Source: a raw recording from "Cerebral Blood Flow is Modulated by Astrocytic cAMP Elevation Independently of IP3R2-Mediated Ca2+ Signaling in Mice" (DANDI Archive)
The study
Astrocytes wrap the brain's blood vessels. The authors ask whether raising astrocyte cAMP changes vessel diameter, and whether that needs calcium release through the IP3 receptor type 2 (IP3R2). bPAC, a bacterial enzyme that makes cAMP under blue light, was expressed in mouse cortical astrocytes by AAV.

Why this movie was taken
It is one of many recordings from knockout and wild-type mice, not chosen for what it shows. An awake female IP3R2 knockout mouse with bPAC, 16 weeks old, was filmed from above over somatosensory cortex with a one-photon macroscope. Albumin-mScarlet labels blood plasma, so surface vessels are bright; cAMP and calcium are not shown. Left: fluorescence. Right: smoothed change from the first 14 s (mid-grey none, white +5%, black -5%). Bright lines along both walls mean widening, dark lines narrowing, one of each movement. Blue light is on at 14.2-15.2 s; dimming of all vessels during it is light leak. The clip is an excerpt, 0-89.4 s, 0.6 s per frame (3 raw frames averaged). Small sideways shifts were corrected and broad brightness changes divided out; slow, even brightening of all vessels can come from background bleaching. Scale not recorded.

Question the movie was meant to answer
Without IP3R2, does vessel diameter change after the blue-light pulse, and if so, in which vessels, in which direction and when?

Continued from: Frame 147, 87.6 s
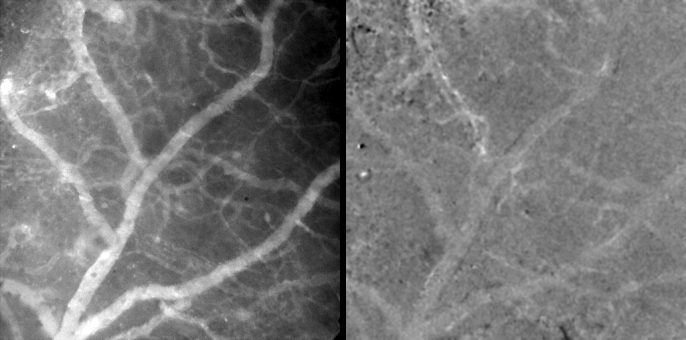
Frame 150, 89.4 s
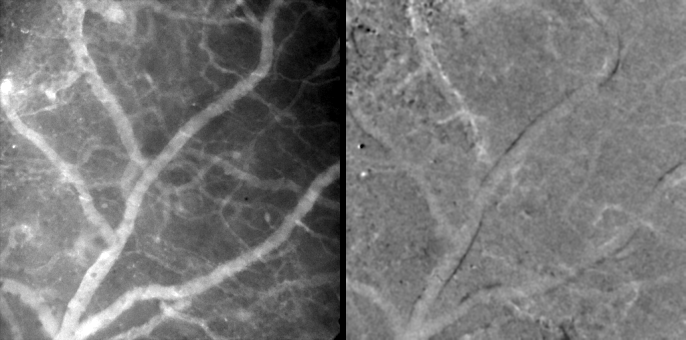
The trunks, probably pial arteries, narrow slightly once more, by about 3%, 73-74 s after the pulse, so the clip ends with the arteries still fluctuating around their pre-light calibre. At 88.2 s dark lines run along both walls of the lowest main trunk and parts of the lower side trunk; the narrowing eases only a little by 89.4 s, and some edges become one-sided as the tissue shifts. Brighter lumens between dark walls support bleaching or depth change, not widening, as the source of the slow brightening.

The small branch over the upper vessel stays bright.

Without IP3R2, the clearest change around the light was a rapid arterial dilation of about 18%, over within four seconds of the pulse and followed by a small, slower widening of a probable vein. Similar but smaller arterial dilations came three times without light. So cortical arteries can dilate promptly without IP3R2, but there was no lasting response to the pulse, and one recording without behavioural data or a light-only control cannot separate bPAC from arousal or a direct effect of light.

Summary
Arterial smooth muscle sets the calibre of pial arteries, whereas veins have little muscle and follow pressure and volume. Astrocyte cAMP could act on arterial tone through endfeet, here without IP3R2-dependent calcium release. Before the light, three large trunks fluctuated together by about 3-4%. They dilated within about a second of light onset, peaked about 18% above rest at 16.8-17.4 s, were back near rest by 18.6 s and about 4% narrow at 19.8 s. This speed and size, and another wide vessel that stayed steady and mostly runs beneath the main trunk, suggest that the trunks are pial arteries and the upper vessel a vein. In awake mice, running makes pial arteries dilate rapidly by about 20%, veins more slowly by about 7% (PMC4181491). The upper vessel widened late, by 2-6% from 17.4 s, and returned over about 10 s. The trunks dilated again without light, peaking at 33.6 s (13%), 54.6 s (8%) and 75.6 s (7%), with a smaller swing at 43.2-43.8 s (5%). Each dilation ended within one to two seconds, and by the end the trunks fluctuated around their original calibre.

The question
The movie answers this partly. Without IP3R2, diameter did change after the pulse: the trunks, probably pial arteries, widened from 15.0 s by about 15% in the main trunk and 27% in the opposite side trunk, and recovered by 18.6 s. The upper vessel, probably a vein, widened slightly from 17.4 s until about 25-30 s. Nothing was sustained in the trunks. A second recording from the same mouse also shows trunks widening by 11-16% at 16.2 s, so the response appears locked to the light. Its cause remains open: astrocyte cAMP, a startle to the flash, or direct relaxation of arterial muscle by blue light, which occurs in mice without light-driven proteins (PMC5290324). Similar dilations without light show that arousal or movement alone probably suffices, and the quick recovery does not follow bPAC activity, which fades with a time constant of about 10 s after a brief flash (PMC8522238). Light-only controls without bPAC, repeated pulses and movement records would separate these.

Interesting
First, the trunks dilated clearly four times, only the first with light, and the opposite side trunk always changed most. The tissue shifted with the first three, which suggests movement or arousal relaxing the arteries, although swelling vessels could also push the tissue. I am confident of the pattern, moderately of the cause. Recording locomotion, whisking and pupil size would test it.

Second, the upper vessel did not follow the fast dilations, but its lumen brightened about half a second to a second after each, and after the first it also widened. Blood reaching a vein after arterial dilation would explain this order. Confidence in the order is moderate; in the vessel's identity, moderate to good. Two-photon line scans of flow direction and diameter would settle both.

Third, a small branch over the upper vessel brightened with the trunks at 15.0-15.6 s and stayed bright for about 12 s, then brightened again from 75 s to the end, but not with the second and third dilations. It could be an arteriole that stays dilated or a vessel that changes depth. Confidence is low. Volumetric imaging with an arteriole label would distinguish them.

